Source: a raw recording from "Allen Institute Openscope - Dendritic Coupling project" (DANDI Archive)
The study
Mice were habituated to Gabor-patch sequences and natural movies whose patterns were violated in later sessions. It asks whether coupling between apical dendrites and cell bodies of pyramidal neurons depends on how well visual input matches predictions.

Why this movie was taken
It is one excerpt of many recordings, not chosen for what it shows. Awake head-fixed male mouse 661749 (Cux2-CreERT2;Camk2a-tTA;Ai93, 116 days), free to run; anteromedial visual area. GCaMP6f in layer 2/3 pyramidal neurons brightens as calcium rises with activity. Two planes filmed together by two-photon: left, nominal 52 µm, aimed at apical dendrites (may include upper somata); right, 163 µm, aimed at cell bodies. Bright cells may ghost at the same spot in the other panel. 9 s movies, 1 s blanks: 'Touch of Evil' forward 0.8-9.8 s; 'flower' reversed 10.8-19.8; 'flower' forward then reversed 20.8-29.8; 'worms' reversed then forward 30.8-39.8; 'flower' forward 40.8-49.8. Running (cm/s, mean per 2.5 s): 45 57 36 40 22 40 42 0 31 47 46 3 44 38 48 36 3 34 23 0. 160 frames, 0-50.12 s, about 0.31 s apart, each averaging three raw frames (9.5 Hz); motion-corrected, denoised; panels shrunk, contrast fixed separately; scale unknown.

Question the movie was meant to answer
How does activity in each plane vary over time, and does it relate between planes, to the movies or to running?

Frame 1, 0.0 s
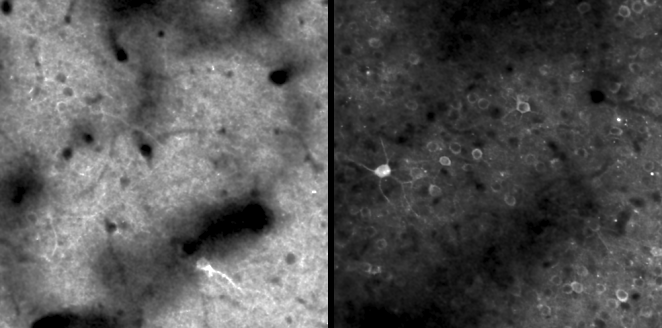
Pyramidal neurons of layer 2/3 in the anteromedial visual area are seen here at two depths. Their cell bodies receive mostly local and feedforward input on basal and perisomatic dendrites, while their apical tufts reach toward layer 1, where feedback from other areas arrives in many cortical circuits. Spikes and dendritic depolarisation admit calcium, which brightens GCaMP6f. The experiment asks whether tuft and soma activity rise together, and whether familiar or reversed movies, or running, change that.

In the shallow plane, densely packed fine processes blend into a bright, felt-like neuropil, crossed by blood vessels that are dark because they carry no indicator and shade tissue beneath. One thick, bright process, swollen at one end, lies beside a large vessel; it may be an apical dendrite or a superficial cell with its dendrite. In the deeper plane, many somata appear as rings because the indicator is largely kept out of the nucleus. One neuron is bright throughout its soma and radiating dendrites.

The screen is still blank and the mouse is already running fast (about 45 cm/s averaged over the opening seconds), so this is not a resting baseline. Most somata are dim, suggesting sparse activity, but one frame cannot separate high calcium from strong indicator expression, especially in the filled cell.

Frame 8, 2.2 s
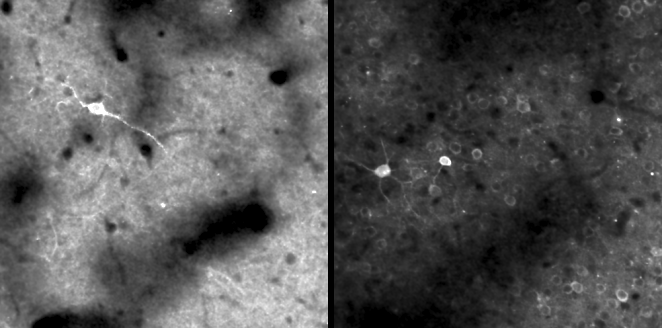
Individual neurons fire briefly and independently while the rest of the population stays quiet. In the shallow plane, the process beside the large vessel loses most of its brightness within about 0.6 s, so its glow was the tail of a calcium transient rather than strong expression. A superficial neuron farther away, faint at first, brightens from 1.9 to 2.2 s along its ring-like soma and opposite dendrites together. A burst of spikes spreading back into the dendrites would explain this, but sampling is too slow to show where the calcium rise began.

In the deeper plane, one soma flashes near 1.6 s and fades, and another brightens sharply by 2.2 s. Neither lies beneath the active shallow cell, so they are probably different neurons and show no coupling between planes. The filled cell changes by no more than a few per cent, about as much as the surrounding neuropil, so these frames give no sign of a calcium transient in it.

The movie began at 0.8 s, but the neuropil shows no clear population-wide rise. With running fast on average throughout, these few events cannot be assigned to vision or locomotion.

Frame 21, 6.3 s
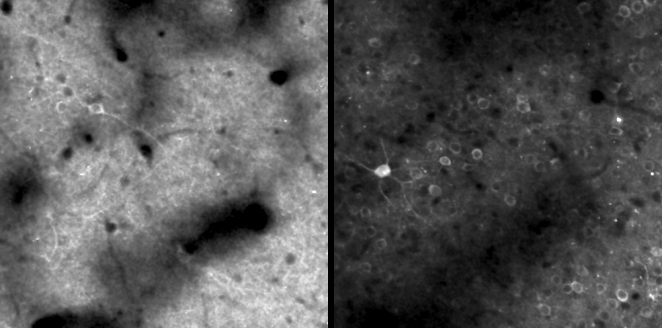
The active superficial neuron fires in at least two bouts. Its soma and dendrites stay bright to 2.8 s, fade partly by 3.5 s, flare to their strongest by 4.1-4.4 s, then decay nearly to baseline by 6.3 s. GCaMP6f usually falls within about a second of isolated spikes, so this glow probably reflects renewed bursts. Soma and dendrites rise and fall together, as expected if spikes spread back into the dendrites, although dendritic input could contribute.

In the deeper plane, the soma already rising at 2.2 s stays very bright until about 4.1 s, with one process lit at first, and is back to a ring by 5.0 s, when another soma flashes briefly. Its long plateau also suggests repeated spiking. The round spot in the shallow plane, clearest at 2.5-3.8 s, matches the first soma's position and timing, so it is most likely its ghost, not a coupled dendrite.

The superficial cell dips while the deep one is at its plateau, and the neuropil barely changes under continuous film and running, so neither looks like a shared trigger.

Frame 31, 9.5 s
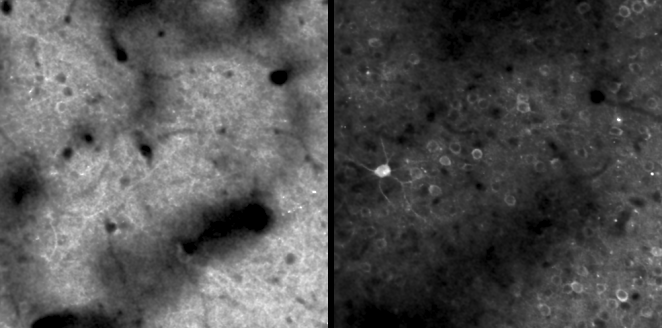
Many shallow sites take up calcium within about a second, around a strong burst in one superficial neuron. This ring-like cell at the end of the large vessel lights up with its dendrites by 6.9 s, peaks at 7.3 s and is nearly dark by 8.5 s, fitting spikes that spread back into the dendrites. It is not the process seen glowing at the start: that one lies a little farther along the vessel and stays dark here, so two superficial neurons border this vessel. The earlier superficial neuron has gone quiet.

Dozens of short segments and puncta far from this cell brighten at 7.3-7.6 s, so the event is wider than one neuron's visible dendrites. Some may be its thin branches or axon, but others probably belong to other cells recruited with it. One, a distant dendrite, follows slightly later, brightest at 7.6-7.9 s; with no soma in view, a back-propagating spike and a local dendritic event cannot be told apart. Small beads beyond the vessel's broad end flare last, strongest near 8.5 s and weak by 9.5 s.

In the deeper plane an edge neuron is bright at 6.3-7.3 s and two small somata flash at 7.6-7.9 s, none beneath the superficial cell. Film and fast running were already continuing, so neither marks the start of this event.

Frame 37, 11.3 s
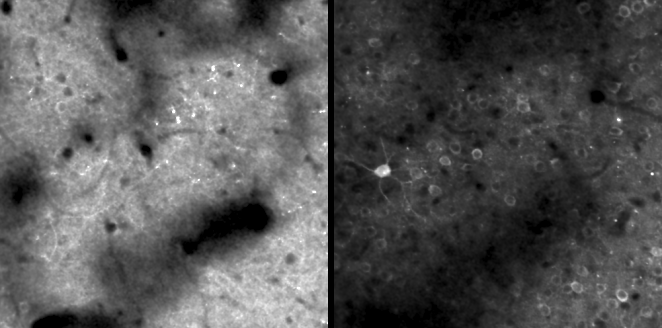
Dozens of small structures in the shallow plane begin taking up calcium together, the second event here shared by many sites but this time without a bright soma or thick dendrite. Both planes stay quiet through most of the blank, and the film's end brings no clear drop in neuropil. A few puncta strengthen by 11.0 s, and by 11.3 s many more are bright, densest in one patch between the vessels with others scattered singly beyond it.

Their near-synchrony suggests a common source. They are probably boutons along one or a few spiking axons, since no active soma or continuous dendrite joins them; spines or thin tuft branches remain possible. Such axons could belong to labelled neurons nearby or in other areas. No deeper soma brightens with them, so these frames show no coupling between planes.

The rise follows the onset of the reversed "flower" movie at 10.8 s, so a visual response is plausible. However, average running is also lower in this period (22 cm/s over 10-12.5 s), and one onset cannot separate the two from chance.

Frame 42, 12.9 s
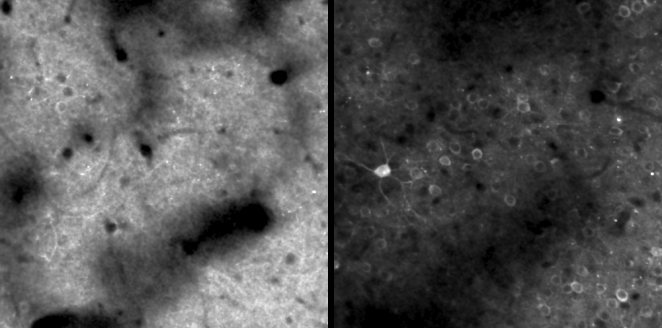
The shared calcium event in the shallow plane peaks and dies away as one, which strengthens the case for a common source. The scattered boutons or tuft fragments are brightest at 11.7 s, when short branched segments link some of them. They have dimmed clearly by 12.0 s, and nearly all are back in the neuropil by 12.6 s. Calcium clearing and GCaMP6f decay after a single short burst in one axon, or a few, would explain this common time course. The linking branches fit an axonal arbor, but thin tuft dendrites are not excluded. A few sites fade later, perhaps through slower clearance or a different source.

In the deeper plane, one soma may flash weakly at 11.7 s and another at the field's edge brightens at 12.0-12.3 s, after the shallow peak. Neither is visibly connected to the puncta, so coupling remains unshown.

The reversed movie continues as the puncta fade, so any visual drive was brief. The 2.5 s running averages are too coarse to time a link to locomotion.

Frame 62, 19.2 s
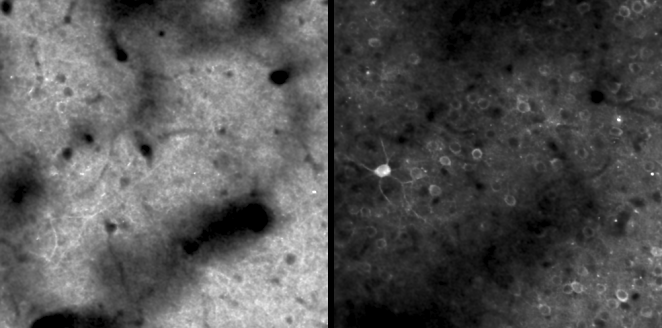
Several deeper neurons become active together for the first time, while most of their neighbours stay dim. An edge neuron leads at 14.5 s. At 14.8 s a bundle of fine branches radiates from a hazy centre, probably the dendrites of a neuron whose soma lies just out of plane. By 15.1-15.4 s a soma near the filled cell, a beaded segment beside it, a second soma and another edge cell are bright. Most of this calcium has cleared by 16.1 s, fitting short spike bursts. Shared input during the reversed movie could recruit this group, but coincidence is possible.

Two different somata flash at 17.0-17.3 s. At 18.3-18.9 s further somata glow moderately and the radiating branches light again, so this neuron fires in bouts.

In the shallow plane a thin scatter of puncta brightens at 14.5-15.1 s, as the deep group fires. Some relight from the earlier patch and none can be traced to a deep soma, so coupling is not shown. A faint branched dendrite appears at 18.3-18.9 s.

The mouse averages about 40 cm/s through the first burst and essentially stops over 17.5-20 s. Neurons fire during that stop, and both planes fall quiet only from about 19.2 s, so firing here does not need running.

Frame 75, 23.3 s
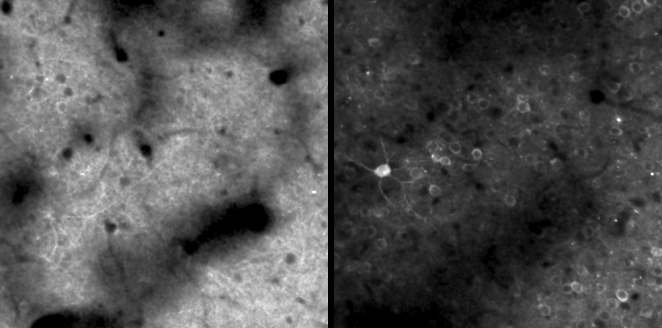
Several deeper neurons become active one after another, in a loose sequence rather than a shared burst. A small fragment flashes at 20.5 s, still in the blank, and a soma at the plane's shaded far edge rises from 20.8 s to peak at 21.1 s. A ring-like soma beyond the filled cell's dendrites and an irregular patch near the filled cell follow, both strongest near 21.8 s; the ring is dim by 22.7 s and the patch decays more slowly. A compact spot and short process touching another soma are bright from 22.1 to 23.0 s and fading by 23.3 s. That last signal may come from a dendrite grazing the plane or part of a neighbouring cell, since the adjoining soma changes little.

The filled cell stays steadily bright while its neighbours fire. Strong expression or high resting calcium probably explain its glow; in other cortical imaging, nucleus-filled GCaMP neurons respond weakly or abnormally (PMC9699699).

The shallow neuropil barely changes and shows no matching events. "Flower" begins at 20.8 s as running resumes (31 cm/s on average over 20-22.5 s), so vision and locomotion cannot be separated.

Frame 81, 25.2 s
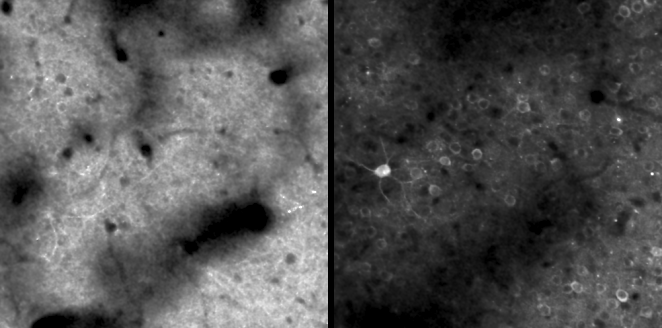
A small beaded neurite in the shallow plane takes up calcium again, while nearly all other neurons stay quiet. The beads lie beyond the broad end of the large vessel, where puncta last flared near 8.5 s. The first brighten at 24.9 s, and by 25.2 s more stand out, spread in a short line or two. Unlike the scattered event at 11.3-12.6 s, this one is confined to a single patch. A spiking axon with several boutons could produce it, as could a short stretch of thin dendrite with active spines; no soma lights up with it to decide between them.

In the deeper plane, the compact spot beside a soma finishes fading by about 24.3 s, so its calcium was transient. No deeper cell brightens with the new beads.

The mouse averages 47 cm/s over 22.5-25 s, yet the neuropil and most somata barely change, so fast running alone does not visibly recruit the population. The moment when "flower" reverses is not given; if it is midway, near 25.3 s, the beads rise slightly before it.

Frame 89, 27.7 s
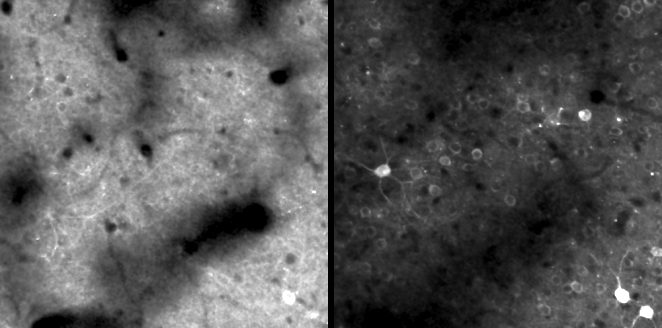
Two neighbouring deeper neurons near the field's edge fire strongly and nearly together after a quiet stretch. One is still a ring at 26.8 s, but by 27.4 s its soma and a forked dendrite are very bright, and by 27.7 s more of the branches stand out. The second rises with it and peaks slightly later. Bursts of spikes spreading back into the dendrites would explain this, though dendritic input could contribute. By 27.7 s a third soma, faint at 27.4 s, is also bright, and so is the radiating bundle of branches beside it. That bundle lit at 14.8 and 18.9 s, the first time without this soma, so it probably belongs to another neuron. Shared input could recruit this group.

The bright shallow bodies match the first two cells in position and timing, so they are most likely ghosts, not coupled tufts. The shallow beads seen at 25.2 s fade, brighten slightly again at 26.2 s and are back to baseline by about 27 s.

Running averages 46 cm/s until 27.5 s, then 3 cm/s, so the burst begins near a slowdown. Cells fired during the earlier stop too, and a reversal at midpoint would precede this burst by about 2 s, so neither link is established.

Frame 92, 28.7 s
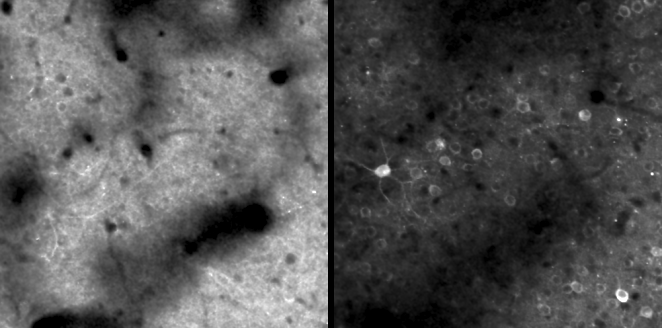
The edge neurons stop their strong firing and clear calcium, fastest in their thin branches. The forked dendrite has largely faded by 28.1 s, while its soma is still very bright; by 28.7 s that soma is a bright ring and its neighbour has lost most of its signal. A dendrite's high surface-to-volume ratio probably speeds calcium removal. The shallow bodies fade with these somata, supporting the ghost interpretation.

The third soma peaks near 28.1 s and is much dimmer by 28.7 s, outlasting the radiating branches, which peak at 27.7 s. Two further sites join late: a soma near the filled cell at 28.1 s and an irregular patch at 28.1-28.4 s. Both also followed the radiating branches at 14.8-15.4 s, in a similar order and at similar intervals. A small group of deeper neurons therefore becomes active together twice, which fits shared input or recurrent connections. Visual cortex is known to hold ensembles that reactivate (PMC8376248), but two events cannot show what recruits this one.

The shallow beads beyond the large vessel's broad end stay at baseline. Film continues and average running is 3 cm/s, so the decay cannot be assigned to either.

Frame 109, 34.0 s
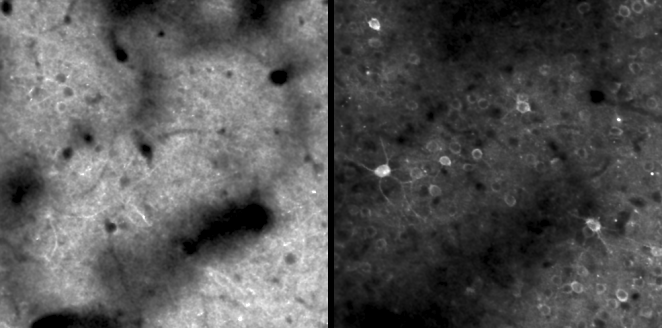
Activity moves to a new set of neurons at both depths. The deep edge neuron finishes clearing calcium by about 30.6 s. In the blank, a compact body beside a vessel at the shallow plane's edge rises from 29.9 s, is intensely bright at 30.3-30.6 s and nearly gone by 31.5 s. Nothing matches it below, so it is probably a superficial soma rather than a ghost. The beads beyond the large vessel's broad end flare over the same period. At 31.2-31.5 s the process near that vessel's narrow end flares and fades by 32.2 s. It is the one that glowed at 0 s, so this superficial neuron fires a second time; its neighbour, active at 7.3 s, stays dark.

In the deeper plane, the soma that plateaued at 2.5-4 s fires again at 32.2 s. At 33.7-34.0 s two widely separated somata are bright, one with its dendrites, with a third, fainter cell in the vessel's shadow. A short shallow dendrite lights up by 34.0 s, with a few spots beyond the vessel, but none lies directly above the active somata, and the vessel hides part of the tissue above, so coupling remains untested.

"Worms" begins at 30.8 s as running resumes (44 cm/s over 30-32.5 s), yet the neuropil barely changes.

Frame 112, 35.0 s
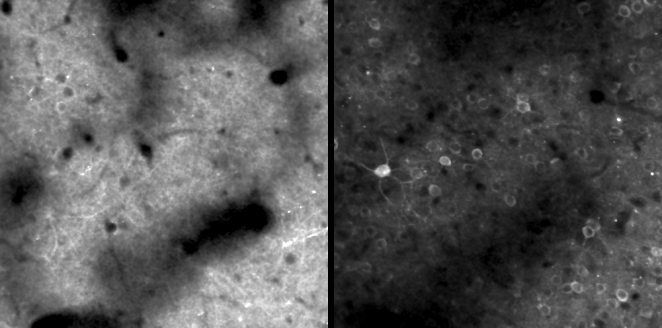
Two touching deeper neurons fire in succession, so even immediate neighbours have separate spike times. The cell with lit dendrites at 34.0 s is already clearing calcium at 34.4 s, when the soma against it, nearly invisible before, brightens as a ring with one short process. That second cell peaks near 34.7 s and is fading by 35.0 s. Shared input or a synapse between them could produce this order, but so could chance. The distant soma peaks at about 34.4 s and is back to a ring by 35.0 s.

In the shallow plane, several short processes and spots beyond the large vessel stay lit at 34.0-34.7 s, just after the first touching cell peaks. The short dendrite fades by 34.7 s, when a long beaded process nearer the vessel's broad end lights up, staying bright at 35.0 s as the second soma dims. These could be axons, or parts of either neuron's tuft displaced sideways from its soma, but no visible continuity and only one pairing leave coupling unproven.

Running averages 38 cm/s, and these rises precede 35.3 s, the likely midpoint reversal of "worms", so the reversal cannot have triggered them if it falls there.

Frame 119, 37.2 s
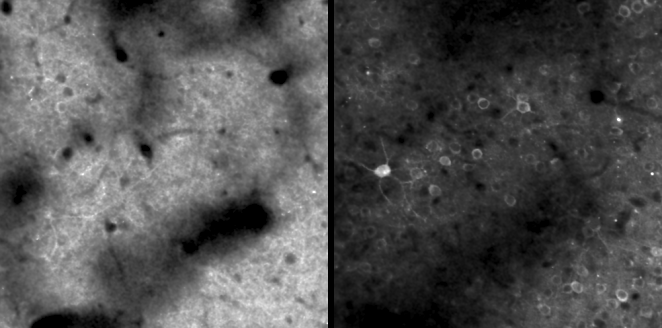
The long beaded process in the shallow plane clears its calcium very quickly, while a separate group of beads nearby is still active. Most of the process has dimmed by 35.3 s, leaving only its end nearest the vessel bright until about 35.6 s. The beads at the vessel's broad end, a few already lit at 35.0 s, are strongest around 35.6-35.9 s with a thin thread joining some, then weaken by 36.6 s. Their later peak suggests a different axon or thin dendrite from the process. They are the same sites that flared near 8.5, 25.2 and 30.3 s, so one source seems to fire repeatedly.

In the deeper plane, the touching neuron is dim by 35.3 s. From 36.6 s a ring-like soma elsewhere, the one that flashed at 5.0 s, brightens slightly.

The beads peak just after the likely reversal, but they started earlier and have flared in a blank, which weakens a reversal response. Running averages 48 cm/s, yet the neuropil shows no broad rise.

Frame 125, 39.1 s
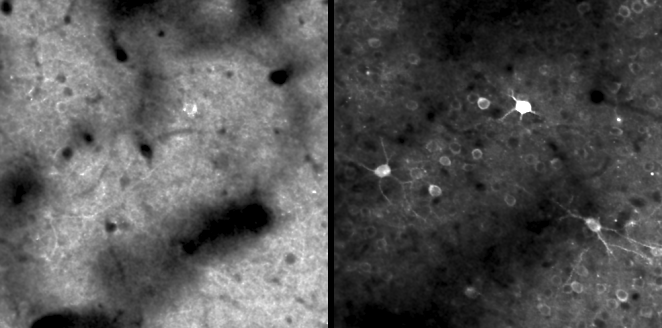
Four deeper neurons fire strongly in a staggered series, with a fifth, fainter one in the vessel's shadow, the densest run of strong somatic events since the edge cells near 27.5 s. One soma, the cell that flashed at 5.0 s, rises abruptly by 37.8 s, stays very bright through 38.5 s and is nearly a ring again by 39.1 s, fitting a short spike burst. A soma near the filled cell peaks around 38.8 s. Another, already rising then, is intensely bright with its proximal dendrites by 39.1 s, when a fourth cell lights up along long branches. This fourth cell is the first of the touching pair, and its partner stays dark. The third and the shaded cell also brightened, more weakly, when it fired near 34 s, so these three are active together twice. In the third and fourth cells soma and dendrites brighten too closely for this sampling to tell spike back-propagation from dendritic initiation.

The two shallow bodies match the first and third somata in position and timing, so they are most likely ghosts. The large vessel lies above the fourth cell, so any tuft directly over it is hidden.

Shared input or recurrent excitation could drive such a recurring group; two events cannot exclude chance. The series begins well after the likely reversal and before the film ends at 39.8 s, while running averages 36 cm/s, unexceptional here.

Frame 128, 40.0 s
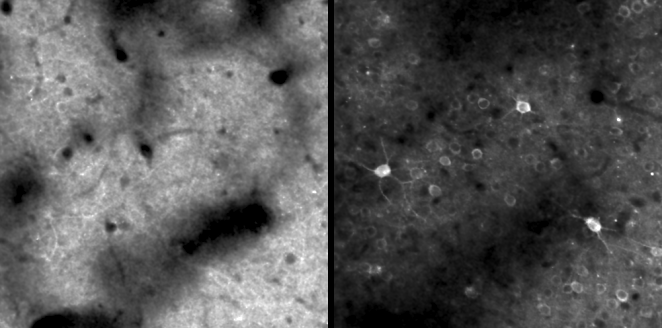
The fourth deeper neuron reaches its calcium peak and begins clearing, completing the staggered series. Its long dendrites are already bright at 39.1 s while the soma is still moderate; by 39.4 s the soma is intensely bright and the branches are at their strongest. Thin branches probably gain and lose calcium faster because of their high surface-to-volume ratio, so this early dendritic brightness does not show that the event began there. By 40.0 s the distal branches have mostly faded and the soma is past its peak. The third neuron is becoming a ring by then.

A faint body appears inside the shallow vessel's broad end at 39.4-39.7 s, directly above the fourth neuron and in time with it. Blood carries no indicator, so this is almost certainly a ghost, strengthening that reading of the earlier bodies. Farther away, a shallow spot that lit at 34.0-35.0 s lights again at 39.7-40.3 s. Both times it follows this neuron's rise by about 0.3 s, and no soma lies at that place below. It could be part of the neuron's tuft, but with two pairings and no visible link this is only a candidate.

The decay starts before the film ends at 39.8 s. A few small deep patches brighten at 40.0 s, too few to indicate an offset response.

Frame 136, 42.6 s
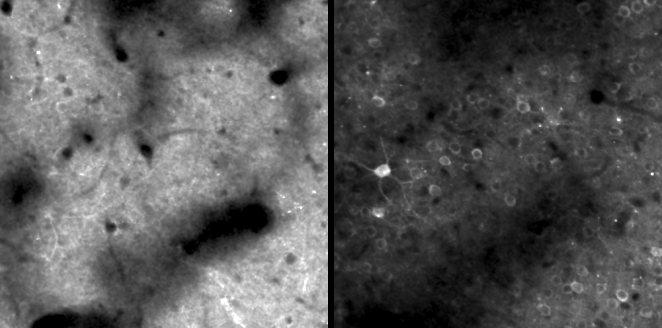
A new round of small calcium events begins as the last two members of the deep series finish clearing. The fourth neuron is still fairly bright at 40.3 s but a faint ring by 41.0 s, so its burst was brief.

In the shallow plane, the beads at the large vessel's broad end light up by 41.3 s, are strongest near 41.6 s and weaken by 42.6 s, consistent with the repeatedly firing axon or thin dendrite inferred earlier. By 42.2 s a thick process across the vessel, another short process and some two dozen other sites are also bright, the most widespread shallow activity since 11.7 s.

In the deeper plane, the compact body near the filled cell that fired at 21.8 s rises again by 41.6 s. By 42.2 s the radiating bundle of branches seen at 14.8, 18.9 and 27.7 s lights a fourth time, showing that one out-of-plane neuron fires in bouts. None clearly matches the shallow signals, so coupling remains unshown.

"Flower" begins at 40.8 s, just before the beads rise, but they have also flared in a blank. Running averages only 3 cm/s until 42.5 s, so this activity does not require sustained fast running.

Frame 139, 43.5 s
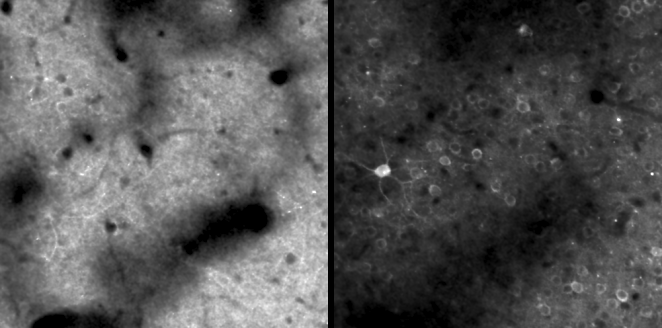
Calcium clears from the cells of the last round while single deeper neurons take their turns. A soma on the far side of the filled cell, already a partly lit ring at 42.6 s, peaks at 42.9 s and is dim again by 43.5 s, fitting a short spike burst. The compact body near the filled cell decays steadily alongside it, and the radiating branches fade back, so both signals were transient. A small soma near the centre glows weakly at 43.2-43.5 s. By 43.5 s the soma at the shaded far edge that fired at 21.1 s lights up again. It and the compact body were active close together then too, though two rounds are too few to call them a group.

In the shallow plane, the thick process across the vessel empties by 43.2 s, faster than the beads at the vessel's broad end, which only weaken. No shallow process brightens above the newly active somata, so this stretch gives no sign of coupling.

Running resumes (34 cm/s on average over 42.5-45 s) as "flower" continues, yet the neuropil shows no lasting rise and events stay sparse.

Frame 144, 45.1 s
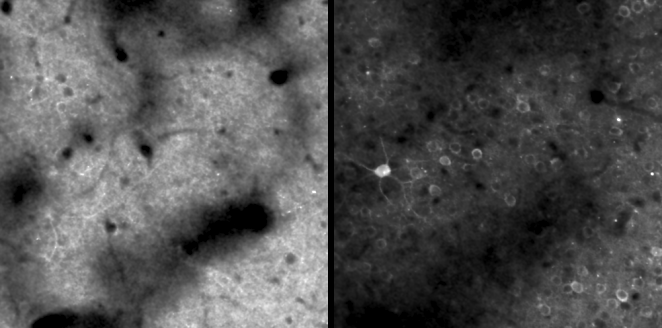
Both planes settle into a quiet spell as the last active cells clear their calcium and no new somatic or dendritic burst replaces them. The soma at the deep plane's shaded far edge is still fading at 44.1 s and back near baseline by about 44.4 s, so its activity was brief, probably a short spike burst. Another deep soma, still a moderate ring at 43.5 s, also sinks into the background. The filled cell stays bright, which still fits strong expression or high resting calcium.

In the shallow plane, the beads at the large vessel's broad end return to baseline without a new flare. With neither plane newly active, this stretch offers no test of coupling.

"Flower" plays throughout and the mouse averages 34 cm/s until 45 s, so neither continuing film nor running is enough to keep these neurons visibly active. Spiking too weak for this averaging to show remains possible.

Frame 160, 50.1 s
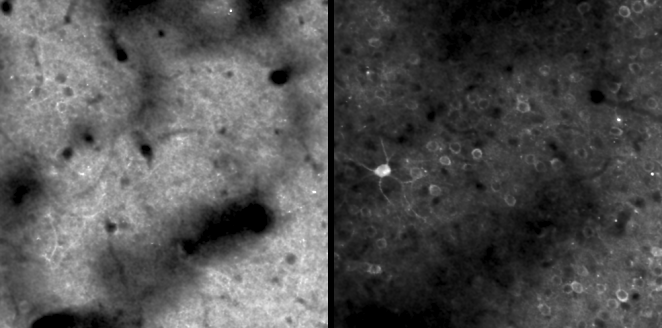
The repeatedly active source at the large vessel's broad end flares once more, then both planes quieten before a lone deeper neuron fires. The shallow beads are strong at 46.0 s, still bright at 46.7 s and back to a few weak spots by 47.6 s. The same sites relight together, supporting one axon or thin dendrite firing in bouts. No deeper soma brightens clearly with them.

In the deeper plane, a soma in the vessel's shadow glows modestly at 47.6 s and is gone by 48.5 s. A few puncta at the far side of the plane then light together at 48.2-48.5 s and fade within a second, probably boutons or spines sharing one source. By 50.1 s a previously dim soma well away from the filled cell is a bright ring with a short process, with no clear shallow counterpart. It is dark at 49.5 s and only faint at 49.8 s, so its rise straddles the film's end at 49.8 s and cannot be credited to it.

Average running falls from 23 to 0 cm/s, yet the neuropil changes by only a few per cent. Across this excerpt, activity is sparse and staggered, without convincing coupling between planes or a consistent link to film or locomotion.

